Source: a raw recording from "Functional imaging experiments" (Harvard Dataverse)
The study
27 head-fixed flies, each labelled in one mushroom body output neuron type (MBON03, MBON04 or MBON22), were imaged by two-photon microscopy in five 5-min trials before, during and after a second fly entered the arena. Housing (single or group) is inferred from file labels.

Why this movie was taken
It is trial 5 of 5 for one adult female, inferred single-housed, on an air-supported ball, 2 h after the second fly entered and with it still present. Her first, alone trial is the control. Neurites of MBON03 (MBON-beta'2mp) are shown in three panels of one field: top, GCaMP6s (green, calcium); middle, GCaMP6s dF/F (black 0 or less, through purple and orange, to pale yellow 2 or more; F0 is each pixel's 20th percentile); bottom, tdTomato (magenta, calcium-insensitive). Single plane, 0.311 µm/pixel, orientation unknown; 300 frames, 1 s apart, each the mean of 8 raw frames, aligned on tdTomato and smoothed. No timed stimulus; walking and encounters are not shown. Focal drift, deformation and bleaching are uncorrected, so changes shared with tdTomato may not be calcium. The authors excluded the first minute because starting the laser scan appeared to affect fluorescence.

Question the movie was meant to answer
Does calcium in MBON03 neurites change over the trial, when and where, and is any change absent from tdTomato?

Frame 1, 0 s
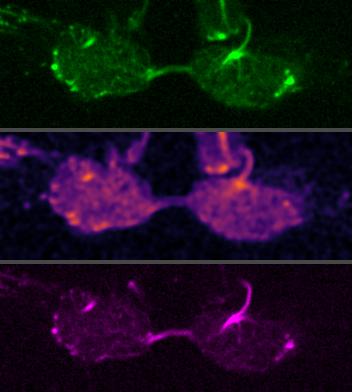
MBON03 is a glutamatergic mushroom body output neuron, one per hemisphere. From other work, its dendrites in the β'2mp compartment collect synapses from α'/β' Kenyon cells, and local dopamine release can change the strength of those inputs; its axons carry the result to protocerebral areas that bias approach or avoidance. This trial asks whether calcium in its neurites varies after two hours with another fly present.

The labelled neurites form two fine-meshed arbors, probably one in each hemisphere, joined by a process that probably crosses the midline. A thick neurite enters one arbor and branches, and bouton-like swellings line the outer edges. These stand out with tdTomato too, so their brightness largely reflects how much labelled neurite is in the plane, not high calcium. The vertical process and the patch at its end near the midline are bright with GCaMP but faint with tdTomato, from higher calcium or uneven expression.

GCaMP dF/F is moderately raised across both arbors, less in the bridge, so the neurites start above their trial baseline. That could be calcium, but the laser has just started, and later bleaching or drift would also leave this frame relatively bright, so it does not yet establish activity.

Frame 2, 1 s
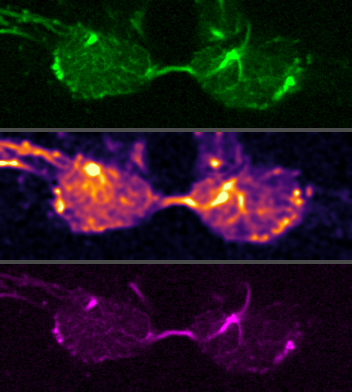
The imaging plane has shifted to a different depth of the MBON03 arbors, so most of this one-second jump in dF/F cannot be read as calcium. In tdTomato as well as GCaMP, the thick neurite now continues toward the bridge and shows a descending branch, long fibres appear beside the far arbor, and the curved entering neurite fades. Each pixel is compared with its own baseline, so a bright branch sliding into a usually dim pixel gives a large dF/F without any calcium entry. The brain probably moved, perhaps as the fly walked or strained.

The best candidate for real calcium is the fine mesh of both arbors, where GCaMP rises by about a quarter while tdTomato rises by only about 5%. The bridge is weaker evidence, because tdTomato along its middle also rises by about a third as labelled membrane enters the plane. Shared synaptic drive could raise both arbors. Scan onset could too: in this fly's four other trials the arbors also reach an early peak within about 3 s.

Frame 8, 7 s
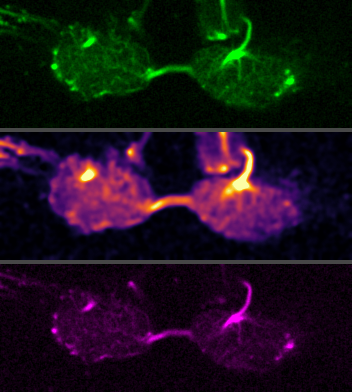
The MBON03 arbors settle back toward their starting depth, quickly until about 4 s and then almost steadily, so the movement at 1 s was a brief displacement that relaxed. The curved entering neurite returns and the descending branch weakens in both GCaMP and tdTomato. Refocusing explains only part of the intense dF/F along the entering neurite: compared with 0 s its GCaMP has about doubled by 6–7 s, while tdTomato is only some 10% brighter, so calcium there has probably risen too. The bridge's brightest spot moves from one end to the other with tdTomato, so it is not a calcium wave crossing the midline. The midline process and its end patch brighten; tdTomato there is so weak that it may mostly be GCaMP light leaking into that channel, so it cannot separate focus from calcium.

The fine mesh holds its high dF/F in both arbors from 1 to about 5 s, peaking near 3–4 s, then begins to fall by 7 s while tdTomato changes far less. A bilateral fall in calcium would fit, as would GCaMP-specific settling after laser onset. The middle of the bridge stays raised, so the decline is not uniform across the neurites.

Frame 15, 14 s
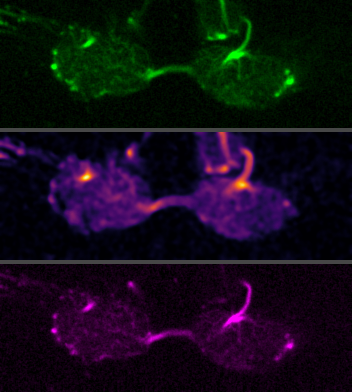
Calcium in MBON03 probably falls across both arbors and the bridge, and this is the clearest evidence so far because 7 s and 14 s sample nearly the same depth. tdTomato shows almost the same branches at only slightly lower brightness, while GCaMP drops by more than a quarter in the mesh on both sides, and also in the bridge and the entering neurite. So broad a fall suits a signal shared by both sides better than a local dendritic event. Easing Kenyon cell input could do it, but a response to scan onset is at least as likely: the same fly's four other trials also open high and decay over the first 10–20 s.

In between, the brain moved again. At 9–10 s the descending branch, the continuation toward the bridge and the outer swellings came into the plane with tdTomato, then left by 13 s, so their dF/F flare was mostly movement. The middle of the bridge stays raised until 11 s, then falls. The midline patch falls less than the mesh.

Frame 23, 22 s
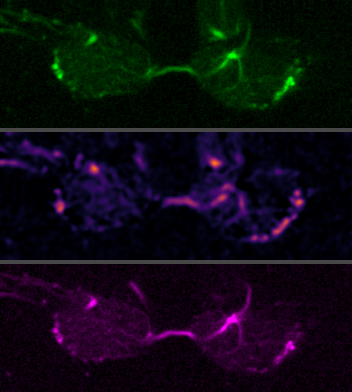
MBON03 loses much of its remaining calcium signal between 18 and 21 s, on both sides at once. Mesh dF/F is almost level from 14 to 18 s, then falls by more than half within 3 s, along with the bridge and entering neurite. The plane at 21 s nearly matches that at 15 s, and tdTomato dims far less, so focus and bleaching cannot easily explain the loss. A plateau followed by a quick drop also fits poorly with smooth laser settling, although early peaks decay over a similar time in this fly's other trials, so an evoked response to scan onset remains possible. Shared excitatory drive may have fallen. Inhibition may instead have risen: the GABAergic output neuron MBON11 synapses onto MBON03 (PMC7909955). GCaMP6s decays over about a second or more, so the drive may have changed faster. The midline patch again falls less.

At 22 s the brain shifts in depth. The descending branch and outer swellings return with tdTomato, so their dF/F is mostly movement. The mesh stays dim, unlike at 1 and 9–10 s when similar branches were in the plane, which supports a real fall in calcium.

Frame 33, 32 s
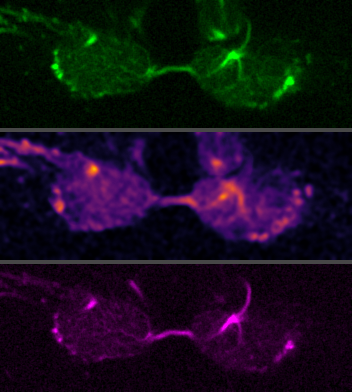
Calcium in MBON03 rises again on both sides, so part of the earlier fall was reversible and cannot be explained by bleaching or laser settling alone, although the rise reaches only about half the opening level. The clearest step is from 25 to 27 s: dF/F climbs across the mesh of both arbors, most strongly in the arbor opposite the entering neurite, and along the bridge, while tdTomato shows the same branches at similar brightness. By 29 s the mesh is dim again, in nearly the same plane as at 22 s. By 32 s both arbors, the bridge and the entering neurite are raised, with tdTomato in the mesh little changed. Successive bouts of shared input, perhaps from Kenyon cells, probably drive these rises, with clearance between them. Nothing here ties them to walking or the other fly.

At 30 s the brain shifts further in depth. The intense dF/F in the branch toward the bridge and the outer swellings appears with tdTomato, so it is mainly movement, and residual displacement still inflates the swellings and descending branch at 32 s.

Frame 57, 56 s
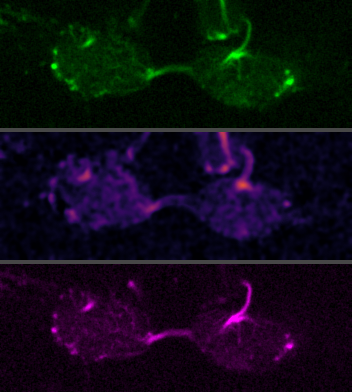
MBON03 goes through two bilateral calcium rises here. The first peaks in the mesh of both arbors at about 33 s and eases by 38 s, partly across a depth shift at 37 s. The second is stronger: from 39 to 43 s, dF/F climbs in both arbors, the bridge, the entering neurite and a short thick neurite segment in the opposite arbor. The descending branch and outer swellings mostly fade as the shifted plane returns, so their flares are partly movement.

The second rise takes about 4 s and ends in stages. Mesh dF/F falls by about a third from 44 to 46 s, holds nearly steady until about 51 s, then drops further by 56 s. tdTomato shows nearly the same plane at 44 and 56 s and dims by only about 5%, against a third for GCaMP, so neither focus nor bleaching explains most of this loss. The quick first step is close to what GCaMP6s decay allows; the plateau after it suggests that shared drive, perhaps from Kenyon cells, weakened but continued for several seconds. The midline process stays raised at 56 s, but it brightens whenever this plane returns, so focus remains likely there. All this still lies within the excluded first minute.

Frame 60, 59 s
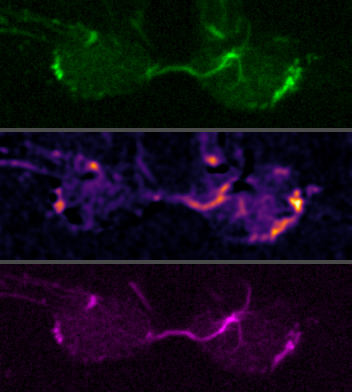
MBON03 shows no new shared calcium rise here: the mesh of both arbors eases a little below the low level reached at 56 s, and the bright branches at 59 s come mainly from another depth shift. At 59 s the continuation toward the bridge, the descending branch, the outer swellings and the long fibres beside the far arbor come into the plane with tdTomato, while the curved entering neurite fades in both signals. Its dF/F falls to zero or below because labelled membrane has left those pixels, which does not show inhibition. The slightly higher mesh signal on the entering-neurite side has no match opposite, so displacement explains it at least as well as local input.

The shift is already under way at 58 s: tdTomato in the entering neurite has dimmed by about a fifth and the bridge's bright spot has moved. Most of the drop in that neurite's dF/F from 57 to 58 s is therefore movement. The mesh dims on both sides in the same second with less change in tdTomato, so some continued clearance of calcium may contribute.

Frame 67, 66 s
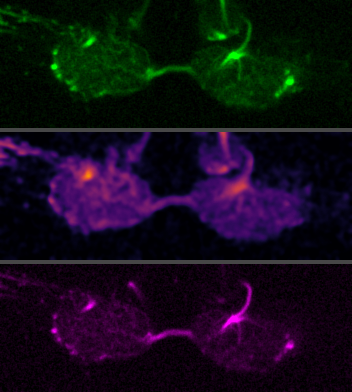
MBON03 enters a new bilateral calcium rise, the first to develop after the excluded first minute, so laser start-up is a weaker explanation. The brain is still moving in depth, but similar planes can be compared. At 60 and 62 s, tdTomato shows much the same descending branch and outer swellings, yet dF/F is higher at 62 s in the mesh of the arbor opposite the entering neurite; the other mesh and the middle of the bridge have barely changed. At 61 and 66 s the planes again nearly match, and by 66 s dF/F has climbed in both arbors, the bridge, the entering neurite and the opposite arbor's short thick segment, without comparable tdTomato brightening.

Shared excitatory drive, perhaps from Kenyon cells, probably increased over several seconds. The opposite arbor rises more, from unequal input or a different depth through each arbor. The midline process also brightens between 61 and 66 s, so focus alone may not explain its changes, though tdTomato there is too faint to be sure.

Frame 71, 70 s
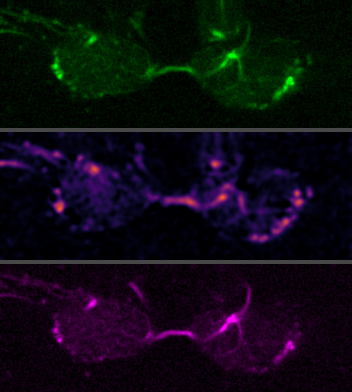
MBON03's calcium rise is brief: it peaks near 66 s, then clears from both arbors over the next few seconds. From 66 to 68 s, dF/F falls across the mesh on both sides while tdTomato shows much the same branches at similar brightness, so most of this loss is probably calcium. Shared excitatory drive, perhaps from Kenyon cells, probably eased; GCaMP6s decays slowly enough that the input could have stopped sooner. The bridge's bright spot shifts toward the arbor opposite the entering neurite in both GCaMP and tdTomato, which suggests a small movement rather than spreading calcium.

At 69–70 s the brain moves to another depth. The descending branch, the continuation toward the bridge and the outer swellings enter the plane with tdTomato, so their dF/F is mainly displacement. The mesh dims further, to near baseline except for a weak residue in the middle of the opposite arbor, but changing focus makes this later fall less certain. The curved neurite's loss accompanies its fading in tdTomato and does not show inhibition.

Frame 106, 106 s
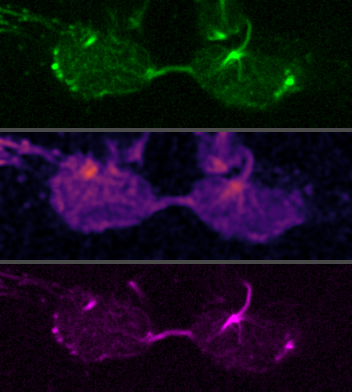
MBON03 falls quiet, then enters its clearest bilateral calcium rise since the first minute. The brain settles near its earlier depth by 76 s, though it keeps shifting briefly every several seconds, and by 88 s dF/F is near baseline in both arbors, the bridge and the entering neurite. Between 88 and 92 s it climbs in all of these, and at 106 s it is higher still. tdTomato shows nearly the same branches at similar brightness at 88, 93 and 106 s, while mesh GCaMP is up by more than half, so neither focus nor bleaching explains the rise. It spans whole arbors, which suits shared excitatory drive, perhaps from Kenyon cells, better than a local dendritic event.

The rise comes in pulses rather than one steady climb. dF/F sags near 96 s and again at 102–104 s as the plane shifts, but the planes at 104 and 107 s are alike and the mesh is much brighter at 107 s, so at least the second dip includes a real fall in calcium. The last pulse then builds within about 2 s, from 104 to 106 s. The midline process is brighter at 100 s than at 82 s in a similar plane, so calcium probably adds to focus there.

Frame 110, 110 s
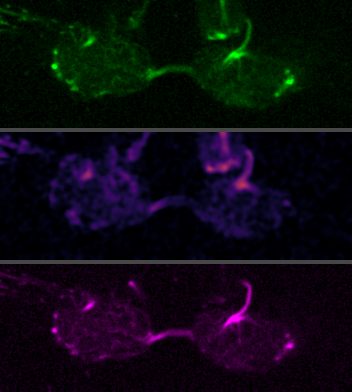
MBON03's calcium rise ends here, and about half of the mesh signal clears from both arbors within 4 s. Mesh dF/F eases from 106 to 108 s, drops steeply from 108 to 109 s, then changes little by 110 s. The brain rocks slightly in depth, but 106 and 109 s share the descending branch, and 108 and 110 s share the bridge's bright end. In each pair the mesh dims on both sides while tdTomato changes far less, so neither focus nor bleaching accounts for the loss. Shared excitatory drive, perhaps from Kenyon cells, probably weakened sharply, because a fall this fast approaches the indicator's own decay; the remaining signal suggests that drive or clearance has not finished.

The entering neurite and the opposite arbor's short thick segment retain more signal than the mesh. Calcium may clear more slowly from thick neurites, which have less membrane per volume, but focus could contribute. The bridge's alternating bright ends follow the movement rather than a travelling wave. The midline process and patch stay almost as bright at 110 s as at 108 s, in a similar plane, while mesh dF/F nearly halves, so calcium there probably clears later.

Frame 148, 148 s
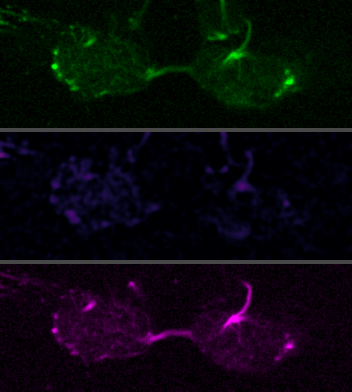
MBON03 clears the rest of its last bout by about 114 s, fires one more strong bilateral bout at 118–119 s, and only then goes quiet. From 116 to 119 s dF/F climbs in the mesh of both arbors, the entering neurite and the bridge to nearly the level seen at 106 s, while tdTomato shows similar branches and brightens by only a few per cent. Half of the mesh signal is gone by about 121 s and nearly all by 122–124 s. So quick and symmetric a pulse suits a brief burst of shared excitatory drive, perhaps from Kenyon cells. The bridge's brightness at 121–123 s accompanies another shift in depth.

Afterwards only small fluctuations appear in the mesh, near 125 and 129 s, and both arbors drift to baseline by 142 s. They are still close to it at 148 s. tdTomato shows nearly the same branches at 110 and 148 s, so neither focus nor a general loss of fluorescence explains the dimmer GCaMP.

The midline process and patch brighten with the bout at 118–119 s but fade more slowly than the mesh, over about 5–9 s, perhaps from local input or slower extrusion; weak tdTomato leaves their identity uncertain.

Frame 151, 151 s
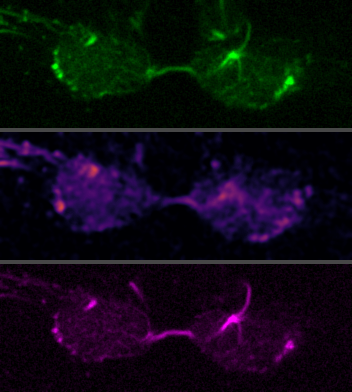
MBON03 probably begins a new bilateral calcium rise, just as the brain shifts in depth. Both arbors are near baseline at 149 s. At 150 s the descending branch, the continuation toward the bridge and the outer swellings come into the plane with tdTomato, so their sudden dF/F is mainly displacement. By 151 s the plane has partly returned and dF/F in the swellings eases, yet the mesh of both arbors brightens further. tdTomato in the mesh stays almost level, so movement alone does not explain this.

Shared excitatory drive, perhaps from Kenyon cells, probably rose within a second or two. The timing could mean that one behaviour both moved the brain and engaged this input, but walking is not shown, and the mesh stayed dim during the shift at 22 s. The curved neurite's low dF/F accompanies weaker tdTomato, most clearly at 150 s, so it does not show inhibition.

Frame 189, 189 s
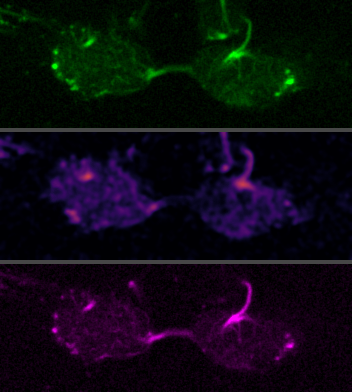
MBON03 pulses repeatedly here, with at least four bilateral calcium rises in less than 40 s. After easing from 152 s to 156 s, mesh dF/F climbs in both arbors to a bout at 158–163 s, falls by 169–170 s, and jumps to a second strong bout at 172–174 s. A weaker one follows near 179 s. At 183 s the mesh is low, and another bout appears at 186 s and is already declining by 189 s. The brain shifts in depth throughout, but 163, 172, 179 and 186 s all lie near the plane with the curved neurite in focus, and tdTomato in the mesh changes far less than GCaMP. Shared drive, perhaps from Kenyon cells, probably arrives in bursts about 7–13 s apart, with calcium clearing in between.

The arbor opposite the entering neurite is the brighter at 163–164 and 186 s but not at 172 s, so the sides do not keep a fixed ratio. Depth explains most of the bright branches and swellings at 158 s and, more strongly, 177 s. The bridge's low middle at 164 and 189 s accompanies weaker tdTomato, so it does not show inhibition. The midline process is also brighter at 164 than 189 s, which suggests more calcium there.

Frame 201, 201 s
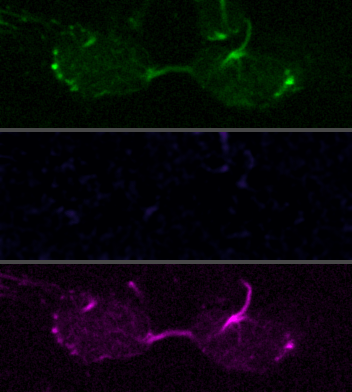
MBON03's bout of 186–189 s ends quickly, and both arbors go quiet. Mesh signal halves or more on the opposite side by 190 s and is low on both sides by 191 s, although depth has shifted then; by 193 s the plane is close to that at 189 s, tdTomato is similar, and the mesh is near baseline. The loss is therefore mainly calcium, probably because shared excitatory drive, perhaps from Kenyon cells, stopped or weakened and calcium was cleared. The remainder fades more slowly through 201 s, with less dimming of tdTomato. Near-zero dF/F means a return to the trial's low range, not necessarily inhibition.

The branch toward the bridge and the outer swellings flare at 190–191 s mainly from displacement, since they also strengthen in tdTomato. In the curved neurite and the bridge end nearest the opposite arbor, dF/F falls between the matched planes at 189 and 193 s, so calcium contributed there alongside depth. The midline process and patch again fade last, consistent with slower clearance or separate input.

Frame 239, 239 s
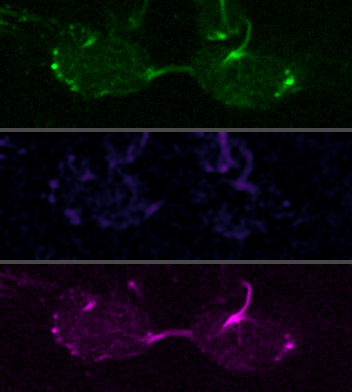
MBON03 stays quiet for about half a minute while the brain moves rhythmically, then begins a weak bilateral calcium rise between 235 and 239 s. From 202 to 233 s the tissue shifts in depth about every 6 s: each time the descending branch, the branch toward the bridge and the outer swellings strengthen in tdTomato and the curved neurite fades. The largest shift, at 227 s, leaves the mesh near baseline like the others, so brain movement by itself neither mimics a bout in the mesh nor needs one. A rhythmic body movement probably causes it, but none is recorded.

By 239 s the plane is close to that at 201 s, with similar tdTomato, yet dF/F is higher in both meshes, the entering neurite and the bridge end nearest the opposite arbor. Shared excitatory drive, perhaps from Kenyon cells, probably returned, though far more weakly than at 106 s. The rise also shows that bleaching has not abolished the neuron's measurable response.

The midline process brightens too, as does a fine process above the opposite arbor, possibly its counterpart, which would suit shared input; both are faint in tdTomato.

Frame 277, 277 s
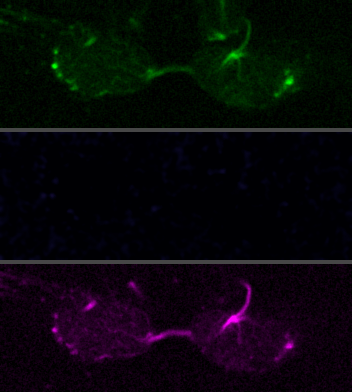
MBON03's weak bilateral rise ends, and the neuron enters its quietest stretch. From 239 to 245 s, dF/F drops to baseline in both meshes; by 247 s the plane is again close to that at 239 s, with similar tdTomato, and they are still there. Shared excitatory drive, perhaps from Kenyon cells, probably lapsed and calcium was cleared. The midline process and patch outlast it: at 246–247 s they are as bright as at 239 s although the mesh is at baseline, and they then fade within a few seconds. This supports slower clearance or separate input. The weak signal left in the midline process until about 257 s resembles that before the rise in similar planes, so it is probably focus; it disappears at 258–260 s as the plane settles slightly differently.

At 264 s a faint rise appears mainly in the arbor opposite the entering neurite, and it is gone within a few seconds. Unequal input to the two hemispheres could explain it, but a slight local tilt of the tissue could too.

The depth rhythm weakens and almost stops from about 258 s. The mesh was just as quiet during the strong rhythm before 235 s, so stillness is not what silences it. Gradual GCaMP bleaching may deepen this low.

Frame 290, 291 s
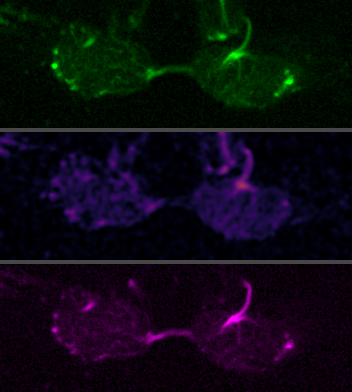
MBON03 breaks its long quiet with a bilateral calcium rise between 287 and 291 s, steepest from 288 to 289 s. The planes at 277 and 291 s nearly match, and GCaMP in the mesh of both arbors is more than half brighter at 291 s, against roughly a tenth for tdTomato. dF/F also climbs in the entering neurite, most visibly at its branch point, and the bridge end nearest the opposite arbor. Neither focus nor bleaching explains this, so shared excitatory drive, perhaps from Kenyon cells, probably returned, though more weakly than at 106 s.

The midline process and the fine process above the opposite arbor brighten mainly by 291 s, after the mesh has begun to rise. Later input or slower calcium accumulation could cause that lag, but the plane was still settling at 289 s.

Brief displacements at 279 and 287 s light the descending branch and outer swellings much more than the mesh. Only the second is followed by a bout, so a displacement alone does not predict one.

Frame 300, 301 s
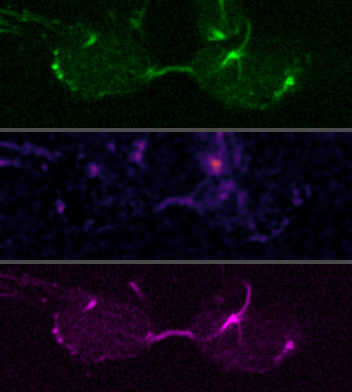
MBON03's last bilateral calcium rise fades slowly, and the arbors approach baseline only in the final frame. At 293 s the brain shifts in depth, so the flare in the descending branch, the branch toward the bridge and the outer swellings is partly displacement. At 298–299 s the plane is close to that at 291 s, and the mesh is dimmer on both sides while tdTomato is only slightly dimmer. The mesh is still partly raised at 300 s. At 301 s it drops further in both arbors, and mesh GCaMP is about a quarter below 293 s with tdTomato there almost unchanged; one frame in a shifted plane cannot show whether the neuron stays quiet. Shared excitatory drive, perhaps from Kenyon cells, probably waned.

The midline process and patch behave differently: they keep brightening after the mesh has peaked, reach their maximum near 297 s, and at 298–299 s are clearly brighter than at 291 s in a similar plane. This is the best evidence of later calcium there, from slower accumulation and clearance or separate input, although tdTomato is too weak there to rule out local focus.

Across the trial, MBON03 shows reversible bilateral bouts with little matching change in tdTomato, but nothing here links them to the other fly.

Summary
MBON03 collects α'/β' Kenyon cell synapses in β'2mp, where, from other work, dopamine can change their strength, and sends the result to areas that bias approach or avoidance. Here its neurites, in two arbors probably one per hemisphere, alternate between quiet periods and bouts of raised calcium lasting seconds to tens of seconds. The arbors start bright, peak near 3–4 s and fall by 21 s. This opening surge occurs in all five of this fly's trials, so scan onset is its likeliest cause. Rises follow near 27, 33 and 43 s. After the excluded first minute, bouts peak near 66, 92–101, 106, 119, 152, 159–163, 172, 179 and 186 s, then weakly near 238 and more clearly at 291–293 s. The neuron is mostly quiet from 193 to 235 s and from 245 to 287 s, and nears baseline in the last frame. Shared excitatory drive, or release from shared inhibition, probably starts these bouts, then calcium is cleared. Separately, the brain shifts in depth, about every 6 s between 195 and 257 s, brightening thick branches and outer swellings without needing calcium.

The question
Partly answered. Calcium does change, reversibly, in both arbors, the entering neurite and, less certainly, the bridge. Matched planes show this best: between 88 and 106 s mesh GCaMP rises by over 70% while tdTomato rises about 5%, and 116–119, 189–193 and 277–291 s agree. The change is not wholly absent from tdTomato, which follows GCaMP weakly at a similar ratio in most structures, as leak of GCaMP light would. Flares in the descending branch, the branch toward the bridge and the swellings usually appear in tdTomato too, so many are largely displacement. The mesh is dimmer late in the trial, but tdTomato also loses about a fifth, so part of that is bleaching or drift. The arbors also rise together repeatedly in the alone trial, so the bouts do not require the other fly. Whether they are larger with it cannot be judged from one fly with different planes and baselines, and without behaviour.

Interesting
First, the midline process and patch often outlast the mesh: by about 4 s after 106 s, at 246–247 s when the mesh is already at baseline, and at 297 s, several seconds after the mesh peak. Separate input or slower extrusion could explain this. I am moderately confident of the lag, but tdTomato there is so weak, and probably partly leak, that it cannot exclude focus or identify the structure. Volumetric imaging with sparse labelling would test it.

Second, both arbors rise together without a timed stimulus; with depth and trend removed their signals correlate at 0.94 with no lag at 1 s resolution. From other work, each MBON03 arborizes in the β'2mp opposite its cell body (PMC4273437), so the bridge probably carries the crossing neurites, and cutting it would also separate arbors from their cell bodies. Kenyon cells could supply the shared drive, or the GABAergic MBON11, which synapses on MBON03 (PMC7909955) and whose stimulation suppresses odour responses of the M4/6 group that includes MBON03 (PMC4893166), could release both sides. I am confident of the synchrony, not of its cause. Imaging MBON03 while silencing each input on one side would separate these.

Third, the arbor opposite the entering neurite rises more at 43, 66, 106, 163 and 186 s, but not at 33, 119, 172 or 291 s. Unequal input is possible, but my confidence is low because tilt or different sampling depth could do the same. Fast volumetric imaging, with ratios to tdTomato in several flies, would test it.

